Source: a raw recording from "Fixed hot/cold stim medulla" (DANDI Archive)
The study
Live larval zebrafish were imaged by two-photon microscopy while the water flowing past them was warmed and cooled. Hindbrain planes were recorded one after another, each during its own run of the same sequence of about 18 min, to ask how neurons of the medulla represent hot and cold.

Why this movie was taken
It is one plane (index 10) of fish 90, 5 days post fertilisation, nac -/-; Elavl3-H2B:GCaMP6s, aimed at the medulla; neighbouring regions may be included. The indicator is in neuronal nuclei: each small spot is a nucleus, brighter when its neuron is active. One grey panel, 0-1068 s, 171 frames, each a 6.3 s average, so faster events are blurred; 0.893 µm per pixel. Smoothed, fixed contrast, no motion or bleaching correction; speckle is photon noise, focus may drift, and the picture may be rotated or mirrored. Approximate water temperature (°C): 24.8 at start; 18.7 at 77 s; 25.1 at 102 s; 24.1 at 135 s; 30.7 at 161 s; 28.7 at 194 s; 34 at 214-224 s; 32 at 320 s; about 18.3 at 413-506 s; about 25 at 540-624 s; about 32.4 at 658-733 s; 25.7 at 806 s; 24.5 at 866 s; about 18.3 at 921-970 s; 29 at 1005-1023 s; 25.3 at 1050 s; 30.5 at 1068 s.

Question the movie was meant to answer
Does the brightness of nuclei in this plane change with water temperature, and if so where and when?

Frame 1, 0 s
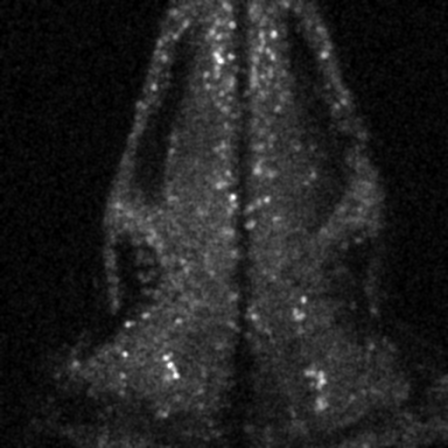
The medulla of a 5-day-old zebrafish larva is at rest in water of about 24.8 °C, before the first cooling. Its two halves flank a dark midline containing few labelled nuclei, and the brainstem narrows toward one end, probably the caudal side where it meets the spinal cord. Neurons carry GCaMP6s in their nuclei, so each spot reports calcium that has risen with firing; this slow, nuclear signal follows sustained activity better than single spikes.

In other larval zebrafish work, trigeminal sensory neurons detect water temperature and send axons into the hindbrain, where circuits transform that input into signals for the current temperature or its change, and then into swimming commands. Warming and cooling will test whether medullary neurons respond to heat, to cold or to both, and whether they adapt.

Already some nuclei stand out from a dim, diffuse population: many beside the midline in the narrow part, a few farther along it, and small clusters on both sides of the broad part. These neurons may be tonically active, perhaps driving posture, eye position or ambient-temperature signals, but they may simply hold more indicator. One frame cannot separate these, and no thermal response can be read yet; this is the baseline.

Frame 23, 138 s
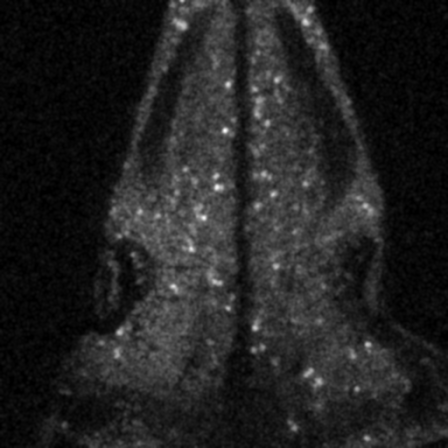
Cooling probably recruits neurons in both halves of the medulla, most densely in one lateral string. Along one lateral edge of the broad part, this string of nuclei is only modestly active at 25-44 s, brightens by 69 s, peaks at 75-82 s as the water reaches its 18.7 °C minimum, is still partly bright at 94 s, and has faded by 107 s at about 25 °C. A midline neuron follows the same course, peaking at 82 s and dim by 119-138 s. Over the whole plane about a third more nuclei stand out at 75-82 s than at 44-63 s, and far fewer by 100-107 s. The rise happens while tissue outlines stay stable, so a cold or cooling signal fits; the fall coincides with some drift, and one trial cannot exclude swim-related firing. Farther along the same side, a single lateral neuron, already active earlier, peaks at 94 s during rewarming and is dim by 132-138 s.

At 138 s, before the main warming, several nuclei in the middle of that half have newly brightened, so temperature alone does not readily explain them.

The first frame is a poor baseline: many caudal midline nuclei and one rostral cluster had dimmed by 25 s while tissue outlines changed, suggesting a focus shift, perhaps with a response to imaging onset; 25-44 s serves better.

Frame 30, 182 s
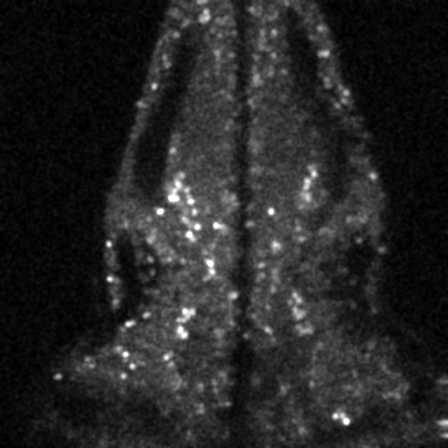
Warming probably recruits paired groups of medullary neurons, but a shift of the imaged plane complicates the reading. As the water warms, nuclei midway between midline and lateral edge begin to brighten on both sides at 144-157 s while outlines are still stable, and a rostral oblique group in the weaker half lights up by 157 s. At 163 s, at about 30.7 °C, the paired clusters become much brighter, more strongly on one side. Many midline nuclei that were visible before disappear in the same step, while tissue edges change shape and new nuclei appear along the lateral rims. Heating, or a movement it provoked, may have displaced the fish, so some of these neurons could simply have entered focus already active. The oblique group's loss at 163 s is equally ambiguous.

Later changes are better evidence for activity, because the outlines then stay nearly stable. The clusters keep strengthening from 163 to 182 s, the oblique group in the weaker half returns, and isolated nuclei near the midline brighten by 182 s. The main clusters remain bright while the water stays warm, which suggests sustained firing, although nuclear calcium decay would prolong a brief burst. Heat coding or swim-related drive could explain this; repeated warming should help separate them.

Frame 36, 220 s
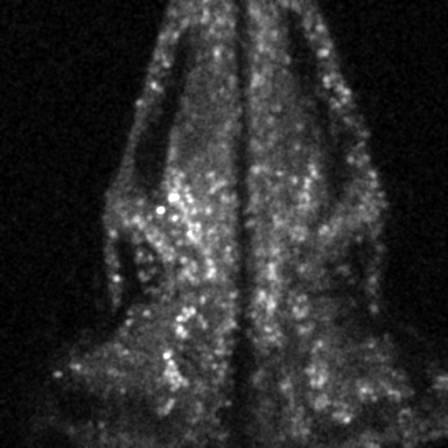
Neurons across much of the medulla probably become active together as the water reaches its hottest point, about 34 °C. Between 214 and 220 s, medial tissue brightens on both sides, most clearly as a column beside the midline in the previously weaker half, along with nuclei around the stronger clusters. The lateral rims and the midline keep their sharpness and outlines through this step, so a population-wide rise in calcium explains it better than movement or refocusing. A noxious-heat response, or the swimming and arousal it drives, could recruit neurons this widely.

Before that, the groups differ. The main cluster and a neuron just lateral to it stay bright from 182 to 214 s, through the dip to about 28.7 °C. On the opposite side, a rostral medial group fades by 201-207 s and partly returns at 214 s, roughly tracking temperature with a lag. Two isolated neurons near the midline, bright at 182 s, lose about half their signal by 188 s and are back at baseline by 195-201 s. Their activity was brief, and it shows that nuclear calcium here can clear within roughly 10 s, so the main cluster's persistence more likely reflects continued drive.

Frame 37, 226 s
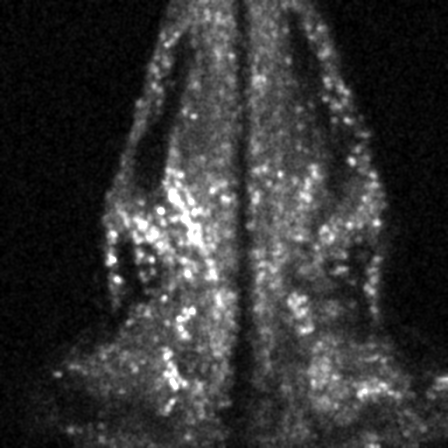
Neurons on the more responsive side probably fire harder as the water holds near 34 °C. The oblique main cluster brightens and its nuclei merge into an almost continuous strand, while a second group lateral to it and several nuclei along that edge brighten strongly. The opposite half gains less, but its rostral medial group, a compact lateral group and some rim nuclei stand out more. Nuclear calcium reports firing with a lag, so this could be the delayed peak of the response to maximum heat, or of a swim bout it triggered.

The medial activation that began at 220 s persists: the column beside the midline on the weaker side keeps nearly the same brightness, and the medial strip on the stronger side gains. Activity that lasts and spreads, while the outlines of the rims stay in place, favours real recruitment of medial neurons over a brief tilt of the plane. Some change in tissue texture remains, so individual nuclei may still enter or leave focus. The main cluster, bright before and after, remains the best heat-responsive candidate.

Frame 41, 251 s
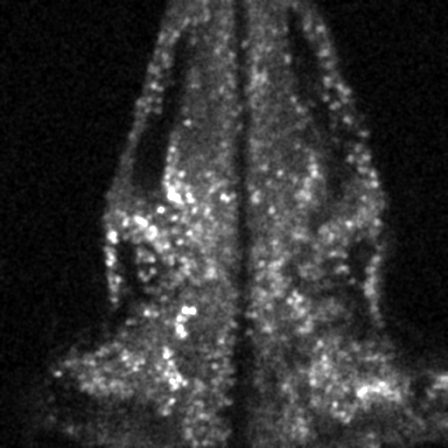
Neurons of the oblique main cluster probably reduce their firing although the water stays hot, cooling only slowly from 34 toward 32 °C. The strand holds close to its peak through 245 s, with its nuclei becoming more separate, then drops sharply at 251 s, when only its caudal end stays strongly bright. Medial tissue on the same side, also high through 245 s, falls in that step, so a broad episode of activity that began near 220 s appears to end after about 25 s. This fits adaptation, a response to the rise rather than the level of temperature, or the end of a bout of swimming or struggling.

Focus still matters for single groups. A medial group at the strand's rostral end is somewhat weaker at 232 s, bright at 239-245 s and weaker again at 251 s, when the tissue texture changes.

Other neurons do not fade together. The group lateral to the strand and a rostral arc of nuclei remain bright, and the medial column in the weaker half is still raised at 251 s, so these neurons have longer-lasting drive.

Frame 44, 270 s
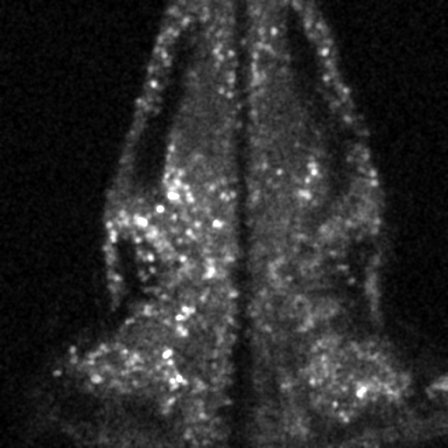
Neurons on the less responsive side probably lower their activity while the water is still hot, near 33 °C, and a core on the stronger side stays active. Medial and rostral groups in the weaker half fade by 258-264 s, and its rostral-lateral cluster shrinks to a few bright nuclei. The strand's caudal end stays bright. This fits adaptation in some neurons and sustained heat drive in others.

The group lateral to the strand and the rostral arc, which had held at 251 s, now weaken too, the arc mainly at 270 s, so their drive may only have lasted longer. The medial group at the strand's rostral end returns at 258 s and persists, though its earlier flicker makes this weak evidence for renewed firing.

At 270 s an isolated neuron near the midline on the stronger side flashes well above its 264 s level, a brief event at steady temperature that suggests spontaneous or motor-related firing. Caudal midline nuclei stand out more clearly on both sides as the medial haze subsides, so their visibility is no evidence of a thermal response.

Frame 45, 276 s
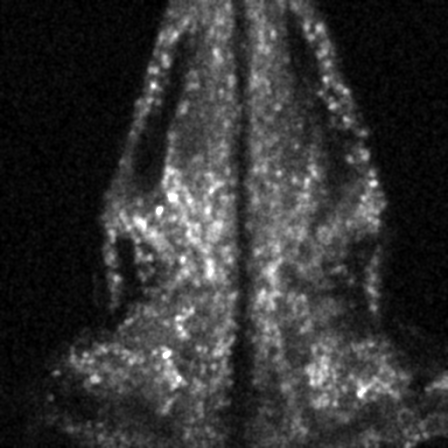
Medial neurons on both sides of the midline probably fire together in a single burst, with the water steady near 33 °C. Medial tissue brightens within one 6 s frame, including the previously quiet half, as haze and streaks in which few single nuclei stand out; densely packed active nuclei and labelled tissue just above and below would look like this. The lateral rims stay sharp and in place, and no new set of nuclei replaces the old one there, so a change of plane or blur is a weaker explanation. Caudal midline nuclei are less distinct because their surroundings brighten. The isolated neuron near the midline that flashed at 270 s is still bright and only beginning to fall.

The pattern resembles the onset at 220 s. A swim or struggle is a plausible cause, since reticulospinal and other premotor neurons lie medially in the hindbrain, but no tail record is available. Steady temperature argues against a simple readout of heat, although heat may have raised the chance of swimming.

The strand's caudal end, the single neuron just lateral to it and the brightest part of the lateral group stay bright throughout, consistent with continuing drive in warm water.

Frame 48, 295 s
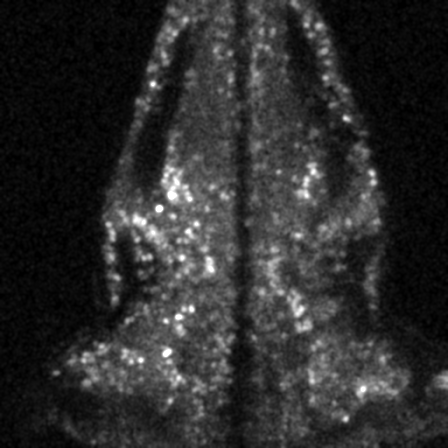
Neurons beside the midline probably fell silent after the burst, leaving calcium to clear. Medial tissue on both sides dims step by step through 283, 289 and 295 s while the water stays near 32-33 °C and round nuclei become distinct again. A rise within one frame and a fall over about 20 s is the course expected of nuclear calcium after a brief, shared burst, perhaps with some weaker firing in between. It is not a lasting medial response to heat. The isolated neuron near the midline decays over the same frames.

As the burst fades, one rostral medial group in the weaker half stands out by 283 s and remains bright at 295 s, without a matching change on the other side. In other larvae, rostral hindbrain groups active on one side are tied to turning toward that side (PMC4841782), so a one-sided motor state is possible; focus could also contribute. The rostral arc on the stronger side mostly disappears at 283 s, returns strongly at 289 s and partly dims at 295 s, so it says little about heat.

The strand's caudal end and its lateral neuron stay bright throughout, strengthening the case for sustained activity or high indicator content, but only cooling can separate these.

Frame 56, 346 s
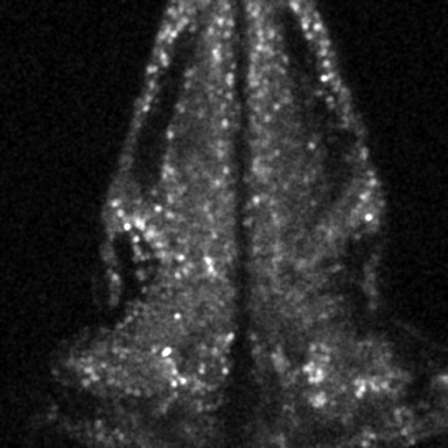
Heat-active neurons may be losing activity as the water begins cooling from about 32 °C toward 18 °C, but a plane shift prevents a clean reading. The strand's caudal end and the group opposite it stay bright through 333 s, then drop by 339 s and are dim at 346 s, while different nuclei emerge near the lateral edges. The lateral neuron beside the strand holds at 339 s and dims by 346 s. This is not clean evidence of lost heat drive, because a nucleus at the same site was equally bright at 82-100 s in cold and rewarming water.

The medial group at the strand's rostral end stays bright, while the water is still near 28 °C. Isolated neurons here lose their nuclear calcium within roughly 10-20 s, so this group is probably still driven.

By 339 s, nuclei near both lateral edges and rostral clusters on the weaker side stand out. Cooling may have recruited them, but they could have entered focus; the cold hold should help separate these.

The weaker side's rostral medial group goes dark by 302 s after about 20 s of activity. That is fast but within what nuclear calcium clearance allows, and outlines do not change, so a brief one-sided episode is likely. The rostral arc mostly fades at 320 s, before much cooling.

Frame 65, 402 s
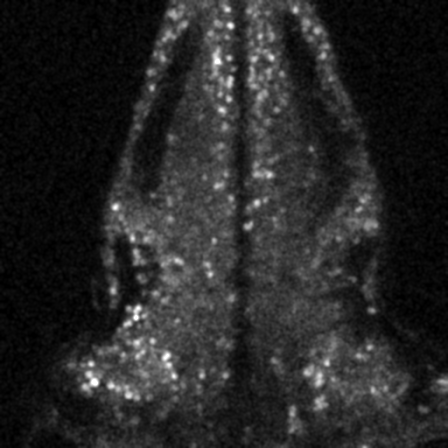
Cooling from roughly 30 °C toward 18 °C probably recruits neurons on the previously heat-responsive side. In its rostral-lateral cluster, nuclei strengthen by 358-364 s and more join along the cluster's border through 383-402 s; this gradual build-up fits cold drive better than a single burst. A chain at the lateral edge just caudal to this cluster grows from 383 s and brightens sharply by 402 s. It may be the string that responded near the first cold minimum, which would suggest a threshold for strong cold, although focus may contribute to the last step.

The strand's caudal end and its opposite partner reappear together at 358 s, at about 26 °C, weaker than at 333 s, and are gone by 371 s. Part of their loss at 339-346 s was therefore loss of focus, and their activity seems to decline with the water over this interval. The lateral group and the medial group at the strand's rostral end also weaken between 352 and 364 s, so the latter was probably still heat-driven at 346 s.

Caudal midline nuclei sharpen on both sides from 383 s, as a view nearer the first frame returns, so drift remains likelier there than cold firing.

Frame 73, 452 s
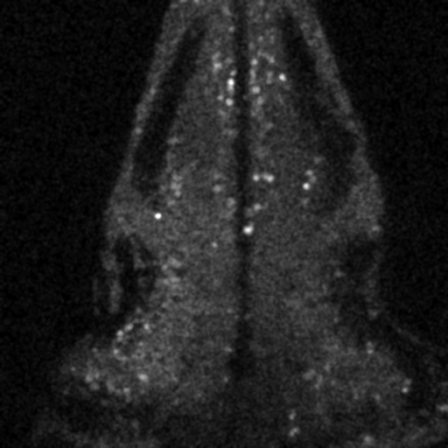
Neurons of the rostral-lateral cluster probably respond to cooling more than to steady cold. With its adjoining edge chain, the cluster is still strongly bright at 408 s, then falls from 414-421 s and is weak by 452 s, although the water is held near 18.3 °C. Adaptation would explain this, so the sustained cold drive I favoured at 402 s now looks less likely. Drift also contributes: nuclei along both caudal rims give way to smooth haze, caudal midline nuclei thin out, and the chain's pattern changes.

The single lateral neuron, at the site beside the heat-responsive strand, does the opposite: faintly visible at 427 s, it is bright by 433 s and remains so. A nucleus here was also bright near the first cold minimum and through the hot period, so it does not select for cold; it may be continuously active or rich in indicator and simply re-entering focus. A small group midway across the opposite half strengthens from 421 s, and a midline neuron brightens, as it did near the first cold minimum, which makes it the better cold candidate. Rewarming should test it.

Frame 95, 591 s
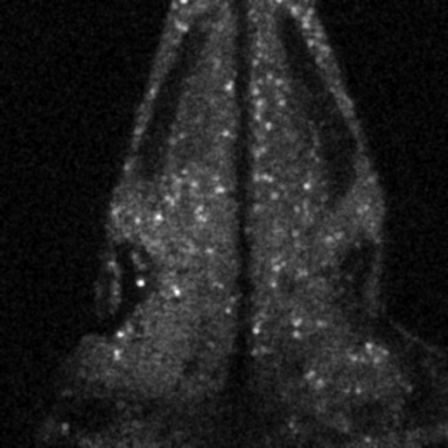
Rewarming to about 25 °C probably ends activity in a cold-active midline neuron, though drift clouds this. The midline neuron stays bright through the 18.3 °C hold, then fades from 515 s to a low level by 571-591 s, as it did after the first cooling. The edge chain has faded by 528 s. The lateral neuron at the strand-side site also drops at 528-540 s, but it is bright again at 584-591 s without new cooling, and two chain nuclei also reappear. Since that lateral site was bright in hot water too, focus explains its flicker better than temperature.

Lateral to it, a second neuron brightens by 490-496 s and a third by 547 s, when a roughly mirror-image neuron lights up across the midline. The third and the mirror-image neuron, and the second with them, dip together at 559 s, flash together at 565 s, and are dim by 591 s. Such shared flicker at steady temperature suggests jitter of the plane or a common input rather than a thermal signal; the second neuron was also bright at 31-38 s.

Many nuclei emerge on both sides from 547 to 591 s at steady temperature. Because caudal rim nuclei return too, drift is likelier than widespread thermal firing.

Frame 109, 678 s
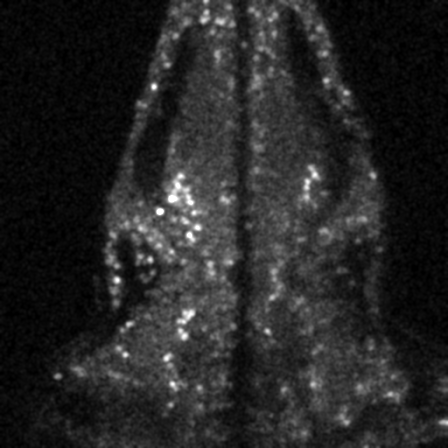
Warming recruits the oblique strand again, on both sides and more strongly on the same side as before, which is the best evidence so far that these neurons respond to heat. In water steady at 25 °C the strand's caudal end and its opposite partner only flicker, at 584 and 615 s. As the water warms, the caudal end climbs from 634 to 647 s and on to 666 s, and its partner follows, much of this before the view changes. The lateral neuron beside the strand is bright from 609 s, before the main warming; a nucleus at this site was bright in cold and heat alike, so it is not a warming response.

By 666 s, at about 32 °C, the whole strand and the rostral arc shine and remain bright at 678 s, consistent with continued heat drive. However, at 653-659 s lateral rim nuclei appear and caudal midline nuclei fade, as in the first warming. Heating probably displaces the plane repeatably, so the arc's abrupt onset at 659 s is weaker evidence. A medial column beside the midline on the stronger side also lights up briefly at 653-659 s without its counterpart; this could be a one-sided motor state or an effect of the same shift.

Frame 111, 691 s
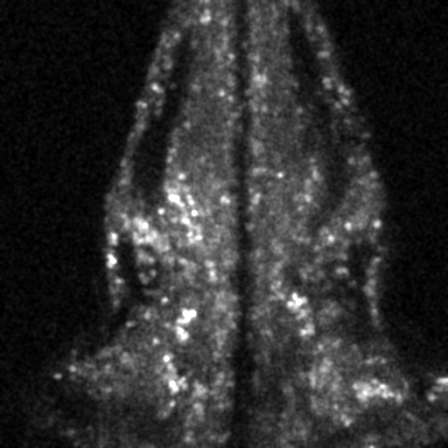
Neurons outside the strand join in while the water holds near 32.4 °C. The group lateral to the strand rises steadily from 678 to 691 s, about half a minute after the water became hot, as it did at 226 s in the first heating; the repeat supports recruitment by strong or prolonged heat. Medial tissue on the stronger side brightens too.

Midway across the weaker half, a rostral medial group is barely visible at 678 s, faint at 685 s and bright by 691 s, and the cluster farther rostral and lateral brightens. The rims keep their outlines and sharpness, so firing is a better explanation than a shift of the hindbrain. This medial group also lit up in other short episodes, at 157, 226 and 283-295 s, so it may follow the animal's motor state more than temperature.

The lateral neuron beside the strand dims by about a third at 691 s and the strand's opposite partner weakens, which a small change of focus or a brief drop in firing could both produce. The strand's caudal end and the arc remain bright throughout, still consistent with sustained heat drive.

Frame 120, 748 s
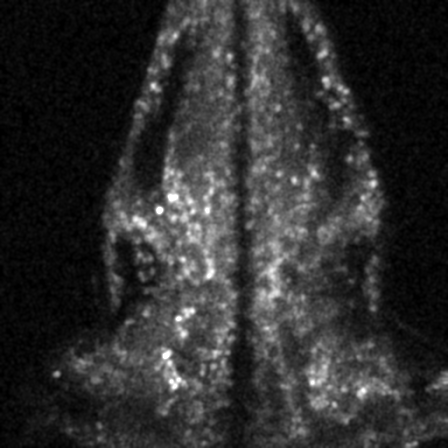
Neurons at the core of the heat-responsive side probably stay active through the end of the 32 °C hold. The strand's caudal end and rostral arc remain bright, though the arc and the rest of the strand weaken somewhat after 697 s. The lateral neuron recovers from its partial dip by 697 s and stays bright. The medial group at the strand's rostral end stands out from 716 s, as it did late in the first heating; this could be slow recruitment or repeatable drift.

The weaker half's rostral medial group switches on and off: bright at 691 s, lower at 703 s, bright at 710 s together with neurons beside the midline on the same side, and low at 716 s. Falls this quick are within what nuclear calcium clearance allows, since isolated neurons in this plane lose half their signal or more in one frame. Short one-sided bursts resemble the turning circuit described in the rostral hindbrain of other larvae (PMC4841782), though its identity here is a guess.

At 748 s, early in cooling, medial tissue brightens on both sides in one step while the rims stay sharp, in nearly the same pattern as at 276 s. Medial neurons probably fired together again, perhaps with a swim; cooling need not be the cause.

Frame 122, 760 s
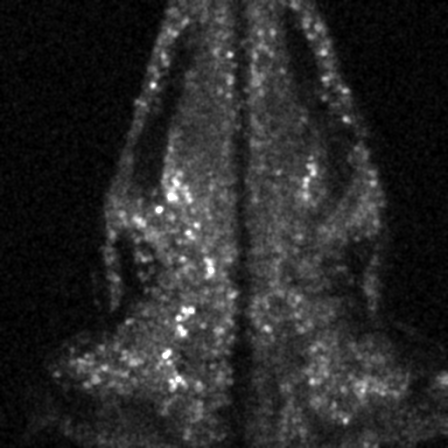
Heat-active neurons on both sides still hold high nuclear calcium early in cooling, at roughly 30 °C by interpolation. The strand's caudal end and the rostral arc stay bright, and the strand's opposite partner stands out again from 754 s. Continued warm drive is the simplest reason, since isolated neurons in this plane clear their calcium within roughly 10 s, although the partner's abrupt return may also reflect refocusing.

The medial activity of 748 s is largely gone by 754 s and absent by 760 s. It was therefore a short, shared burst that faded faster than the one at 276 s, as expected if firing stopped at once. It leaves no lasting medial response to the start of cooling.

On the stronger side, nuclei in the rostral-lateral cluster become more distinct between 748 and 760 s, but this only restores their level before the burst. Unlike in the previous cooling, no build-up has begun.

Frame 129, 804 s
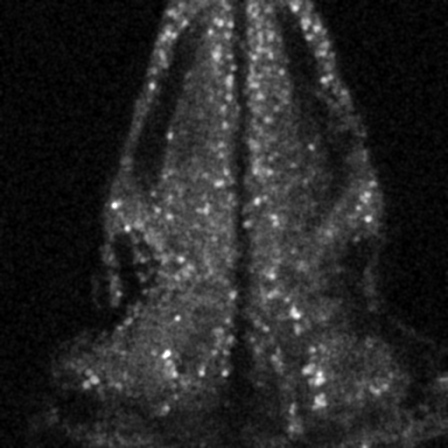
Heat-active neurons on both sides probably lose activity as the water cools toward 25.7 °C, although the plane shifts too. The strand's caudal end and its opposite partner dim at 773 s, nearly vanish at 779-785 s, return at 792 s and are gone by 804 s; the loss and return mean that focus contributes. Yet when they return at 792 s they are clearly weaker than at 760 s, favouring a real decline with falling heat drive, as in the first cooling. The lateral neuron dips and returns in the same frames and fades by 804 s; as a nucleus at this site was bright in cold water too, focus is the likelier cause of its fading. Most of the rostral arc disappears abruptly by 766 s, more like a focus change.

The rostral-lateral cluster fades from 773 s instead of building up, so it does not repeat its earlier cooling response over this range.

In the weaker half, rostral clusters brighten by 773-779 s and persist, its rostral medial group switches on from 792 s, and nuclei appear at both lateral edges, as in the previous cooling. They may be cooling-active, but caudal midline nuclei return as well, so repeatable drift could explain this.

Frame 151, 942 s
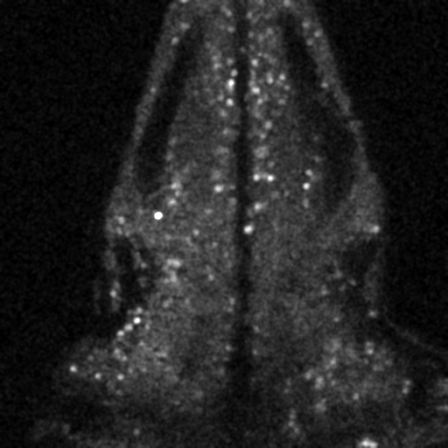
Cooling toward 18.3 °C probably recruits a small set of neurons again, now for the third time in the edge chain. The chain is dim near 25 °C, begins to brighten at 892-898 s as the water cools, and is strongest at 917-936 s. The midline neuron strengthens over the same period and is brightest at 929-942 s, as it was in both earlier cold periods, so it is the most repeatable single cold candidate here. The view closely matches that of the first cooling, so these repeats compare similar depths, though not one depth at two temperatures.

The single lateral neuron at the strand-side site is modest through 873 s, bright by 898 s and brightest at 942 s. It was as bright in hot water, so its late gain more likely marks its return to focus, or continuous activity, than cold drive.

The weaker side's rostral-lateral cluster peaks near 917 s, then dims at steady cold, consistent with a transient response to cooling.

Rostral clusters bright at 804 s fade stepwise by 898 s, mostly before strong cooling, so they lack sustained cold drive. Caudal rim nuclei give way to haze, as in the earlier cold hold, so repeatable drift may contribute to all of these changes.

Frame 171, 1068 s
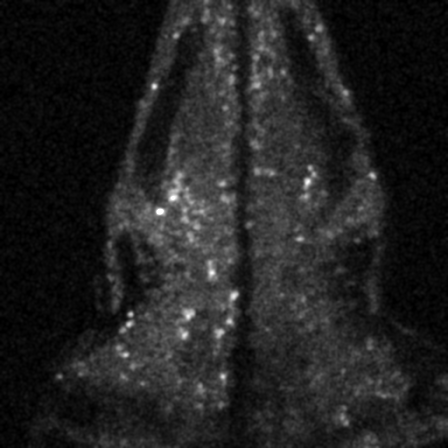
Rewarming probably removes cold drive from some neurons and recruits the heat-responsive strand a third time. The midline neuron dims from 986 s and is lowest at 1005-1017 s in warm water, which supports a cold response, though it partly brightens again at 1036-1055 s. Strand nuclei appear at 1017-1024 s near 29 °C and peak at 1030-1036 s together with the medial group at the strand's rostral end, just after cooling begins. They then fade by 1055-1061 s after the dip to 25.3 °C. At 1068 s, near 30.5 °C, the strand's caudal end, its opposite partner and the rostral arc are strong again. Activity thus follows temperature with a lag, although the plane is unsteady here.

The lateral neuron at the strand-side site stays bright from the cold hold into warmth, apart from a dip at 999-1005 s beside two lateral neighbours. A nucleus at this site is therefore not selective for heat or cold.

Rostral medial groups take turns: the stronger side at 1011-1017 s, the weaker at 1024 s, mainly the stronger at 1036 s, the weaker at 1055 s, and the stronger at 1068 s. They may belong to the left-right turning circuit described in rhombomeres 2-3 of other larvae (PMC4841782), but tilt could also contribute.

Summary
In other larvae, trigeminal neurons carry water temperature into the hindbrain, where circuits turn it into temperature, change and swim-command signals. Here part of the medulla followed temperature. As the water warmed, an oblique strand of neurons on one side, and a weaker partner opposite, gained nuclear calcium (144-182, 634-666 and 1017-1068 s). Near maximum heat the strand and medial neurons on both sides rose together (220-245 s), then the middle of the strand dropped at 251 s, while its caudal end stayed bright. It lost activity during cooling, returning weakly at 358 and 792 s before disappearing. Isolated neurons here cleared their calcium within roughly 10-20 s, so brightness lasting minutes implies continued drive, with adaptation in part of the group.

Cooling probably recruited an edge chain (peaks at 82, 402 and 936 s) and a rostral-lateral cluster, which built up at 358-408 s and faded during steady cold. A midline neuron brightened in all three cold periods and dimmed on rewarming. Medial neurons also fired in short bursts (276, 748 s) at nearly steady temperature, perhaps with swims. The plane shifted with temperature, most abruptly at 163 and 653 s, altering which neurons were visible.

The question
Yes, at particular sites, and heat gives the best evidence. The strand and its partner are bright in every warm period and weak at 25 °C and in cold. Depth differs between some of these views, but three other planes of the same fish (7, 8 and 13) also brighten at the strand in the heat, and none shows it as bright at 25 °C or in cold. Focus alone is therefore an unlikely explanation.

Cold responses are smaller. The edge chain and midline neuron repeat three times, and planes 7 and 8 also show a rostral-lateral cluster bright near 400 s and weaker in steady cold. Responses in caudal midline, rim and rostral-arc nuclei remain unresolved in this plane because they change with focus. In one plane of another larva, cold brightened far more nuclei than heat, so the balance seen here may depend on fish or depth. Temperature itself cannot be separated from swimming that it triggers.

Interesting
1. The strand region is stronger on one side in both long heatings, and so in all four planes examined. A tilted plane is therefore less likely; lateralised processing, unequal heating or unequal imaging of the two sides remain. Confidence is moderate that the imbalance is real in this fish, low for its cause; many fish, with the flow direction reversed, would test it.

2. A neuron just lateral to the strand is bright in heat (157-339, 609-797 s) and in cold (82-107, 433-515, 917-992 s), and dim mainly when the view resembles the first frame. It is probably continuously active or rich in indicator, and a warning that a single nucleus can mimic either response. Confidence is moderate, as two stacked neurons could share the site; depth-corrected imaging would decide.

3. Rostral medial groups are active in short one-sided episodes (weaker side at 157, 283-295, 691, 710, 1024 and 1055 s; stronger side at 653, 1017 and 1068 s). They might belong to the turning circuit of rhombomeres 2-3 (PMC4841782), whose left-right switching speeds up in warmer water in other larvae (PMC10171858). Confidence is low, because 6 s averages blur fast switching and one stronger-side episode coincides with a plane shift; faster imaging with tail tracking at fixed temperatures, then unilateral ablation, would test it.

